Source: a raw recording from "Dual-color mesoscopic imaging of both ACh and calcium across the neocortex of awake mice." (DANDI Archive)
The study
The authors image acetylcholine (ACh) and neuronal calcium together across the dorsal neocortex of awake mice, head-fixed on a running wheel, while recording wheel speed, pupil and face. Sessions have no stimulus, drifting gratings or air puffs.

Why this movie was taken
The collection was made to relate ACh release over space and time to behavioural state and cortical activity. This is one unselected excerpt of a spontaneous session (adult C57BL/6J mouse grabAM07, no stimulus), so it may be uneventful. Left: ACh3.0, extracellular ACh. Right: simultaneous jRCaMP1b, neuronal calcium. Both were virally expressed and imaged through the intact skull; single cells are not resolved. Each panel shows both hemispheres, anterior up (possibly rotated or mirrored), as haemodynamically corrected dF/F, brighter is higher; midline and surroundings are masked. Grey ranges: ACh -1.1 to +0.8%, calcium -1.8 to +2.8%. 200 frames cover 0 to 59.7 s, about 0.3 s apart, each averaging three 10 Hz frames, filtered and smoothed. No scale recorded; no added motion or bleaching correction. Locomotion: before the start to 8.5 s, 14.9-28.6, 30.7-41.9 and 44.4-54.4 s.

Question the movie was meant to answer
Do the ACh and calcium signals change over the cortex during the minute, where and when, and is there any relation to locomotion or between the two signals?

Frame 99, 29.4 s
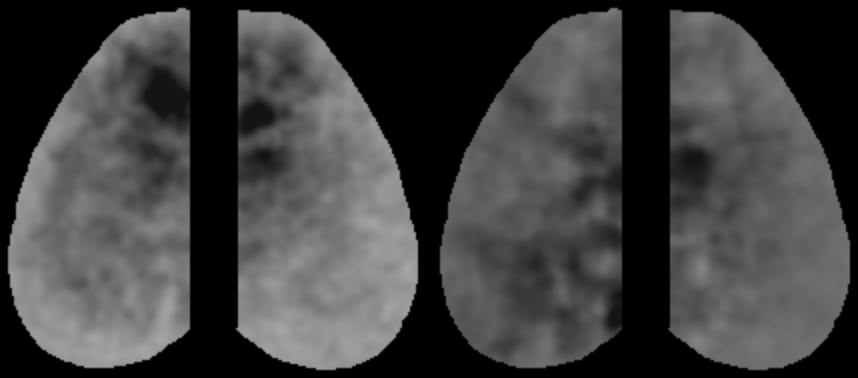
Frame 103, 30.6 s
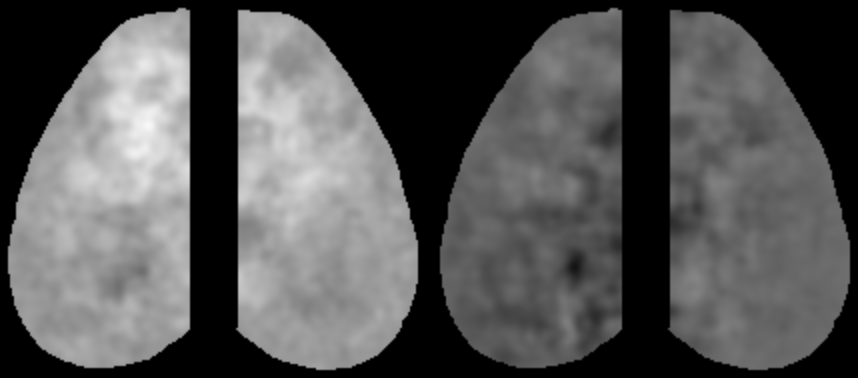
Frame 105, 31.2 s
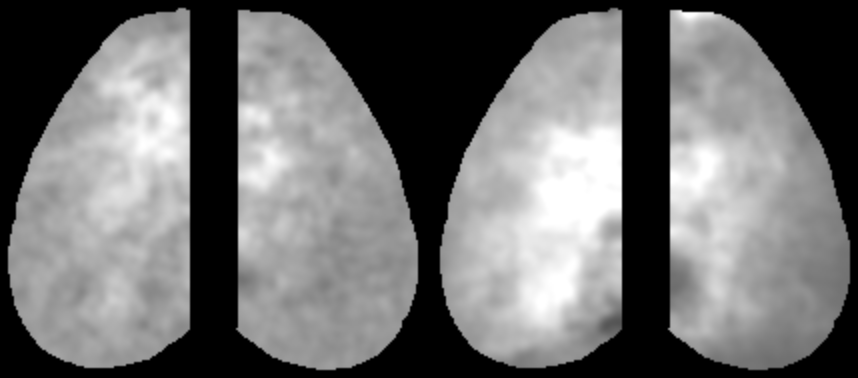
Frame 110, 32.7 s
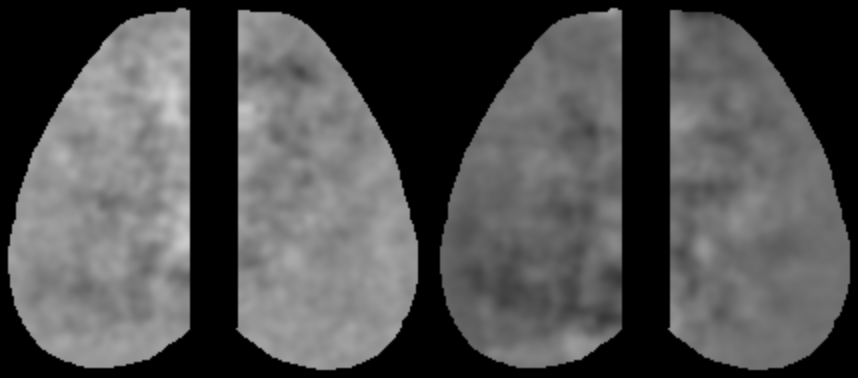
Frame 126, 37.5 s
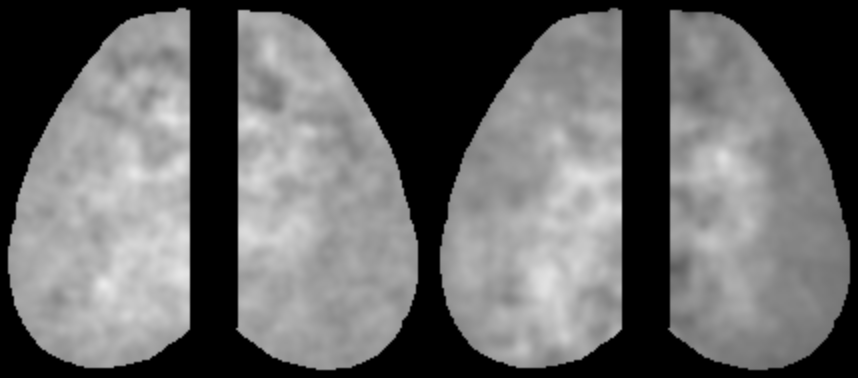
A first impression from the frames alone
ACh signal moves in opposite directions in frontal and more posterior cortex, in both running and rest. Seen: the ACh signal itself forms a front-back dipole of either sign. At 25.5 and 45.9 s the anterior frontal zone is low while central or posterior ACh is raised, with the mouse running. At 56.1 s the same layout occurs at rest. At 47.7 and 54.3 s it reverses, with frontal ACh high and medial-central ACh low. The notes stress ACh against calcium; this is an opposition within the ACh channel that survives changes in locomotion. Known: basal forebrain cholinergic neurons have partly topographic cortical projections, and regionally uneven ACh signals have been reported. Inference: frontal- and posterior-projecting cholinergic groups may take turns, so one arousal signal would not describe the minute. Uneven haemodynamic correction is the main alternative.

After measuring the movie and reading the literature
Frontal acetylcholine follows running differently from rear cortex
In short recordings from three running mice, the acetylcholine signal at the front of the cortex did not take turns with that further back; instead, in 8 of 11 running bouts (left side) the rear signal was already low in the last 1.5 seconds while the front held up, a pattern that calcium shared and that may be partly optical.

Tests that this finding needs and that could not be run: the 395 nm raw channel, a ligand-insensitive sensor and whole sessions. A test that could be run came out against ACh specificity: calcium shows the same end-of-running contrast (10 of 11 bouts).

The frames picked do show front-back gradients in ACh. At 25.5 s frontal ACh is -0.24% with central and posterior at +0.13%; at 47.7 s it is +0.40 against -0.14 and -0.21%. The gradient is bilateral (r=0.89), so not pixel noise.

It is not evidence that frontal and posterior ACh move in opposite directions. None of six movies, from four mice, shows a negative correlation between them; in this one r is 0.26 left and 0.49 right. Opposite-sign frames number 20 of 200, where chance gives about 40. The one dissenting value, -0.21 on the left in running far from transitions, is +0.18 on the right. An added anti-phase component of 0.15-0.2% would have been visible. Nor is the gradient independent of running: frontal minus posterior averages +0.20% running and -0.34% at rest. Removing the cortex-wide mean, as the first reader proposed, gives negative values in every movie, but the subtraction builds that in.

A better description is one shared signal plus a frontal component of larger amplitude and different timing. The residual map is similar in four mice. In the last 1.5 s of running, front-minus-rear ACh is raised in 10 of 11 bouts on the left and 9 of 11 on the right, in three mice, and survives other window lengths and dropping bout onsets (p at most 0.017). Rear ACh is lower in 8 of 11, but in neither bout of mouse AM06. Frontal ACh is raised on the left but not significantly on the right, so it holds rather than rises. After the stop, frontal ACh falls furthest in all four main bouts. This accounts for the 54.3 and 56.1 s layouts, not for the mid-run frames. The analysis was post hoc.

Cause is untested. Averaging and smoothing could not produce the map, but uneven haemodynamic correction could contribute, and the mouse may simply be slowing.

The archive's record already calls the signal spatially heterogeneous; the paper could not be opened. The nearest paper I opened reports a dominant global cholinergic signal with a weaker heterogeneous part, and warns of artefact in decorrelation during walking (PMC10238096). Turn-taking is not supported. Only the staggered decline at the end of running was not found in what I could read.

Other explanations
(1) Turn-taking of frontal and posterior cholinergic groups, about 7%. For: isolated opposite-sign frames; L r=-0.21 in running far from transitions. Against: 0 of 6 movies negatively correlated, opposite-sign frames below chance in main, right hemisphere positive. Partial correlation after removing the cortex mean is negative in 6 of 6 (-0.36 to -0.87), but removing a mean that contains both regions builds negativity in, so this is not independent support. Needed: axons of both groups imaged together; cannot be run.
(2) Incomplete haemodynamic correction or unequal expression contributes materially, about 40% (may coexist with the best explanation). For: a single 395 nm control; stereotyped maps; ACh tracks local calcium (r 0.40-0.81); calcium shows the same end-of-bout contrast. Against: posterior ACh-calcium lag of 0-1 frame is quicker than a typical 1-2 s vascular response (established knowledge); the contrast survives calcium regression; amplitude alone cannot give different timing.
(3) The mouse is slowing: rear cortex may track declining speed and frontal cortex some other movement. About 40% and compatible with the best explanation; only 3 s mean speeds were available, and face data were not.
(4) Brain motion, about 10%: the patch is broad and bilateral, but motion was not corrected.
(5) Random noise, under 5%: L/R dipole r 0.80-0.94 in 5 of 5 locomotion movies.

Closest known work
Nearest opened: PMC10238096 (opened passages): cholinergic axons across dorsal cortex dominated by a global behavioural-state signal with a weaker heterogeneous part. Same conclusion; differs in using axonal calcium and giving no frontal map; it warns that movement-related decorrelation may be a fluorescence artefact. What is left as possibly new is only the front-rear staggering at the end of running. Lohani et al. 2022, PMC10661869 (could not be opened): same data and the same general claim of heterogeneity. PMC8654357 (opened passages): rostral and caudal basal forebrain cholinergic groups differ, with shared responses; bulk somatic recording, no cortical map. PMC13251989 (opened passages): ACh differs between prefrontal and sensory cortex by photometry, for sound and arousal, not running offset. PMC11177117 (opened passages): ACh3.0 widefield with red calcium and haemoglobin-based correction; method only. PMC7758062 (abstract only): regional specificity of cholinergic fibres.

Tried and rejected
A fixed anti-phase relation: rejected by raw and within-state correlations, opposite-sign counts and an injection test. Frontal as a delayed copy of posterior ACh: lags did not improve cross-validated prediction (R2 0.68 at zero lag, 0.65-0.66 with lags). Dipole as a copy of the calcium dipole over the whole movie: r=-0.12 in main, but +0.60 to -0.44 elsewhere, and regional calcium with lags explains 32-76% of it in-sample, so a calcium-linked part is not excluded. Partial correlation on the global mean: rejected as biased. Independence of run state: rejected. ROIs were set on main and reused; registration between mice is approximate. Averaging three 10 Hz frames limits timing to 0.3 s and spatial smoothing blurs borders, but neither could create a 1 s regional difference or a front-rear map; the lack of a mean-removal step means the display did not build in the dipole. The 60 s excerpt could make a chance run of frames look like a rule, which is why counts over other movies were used.

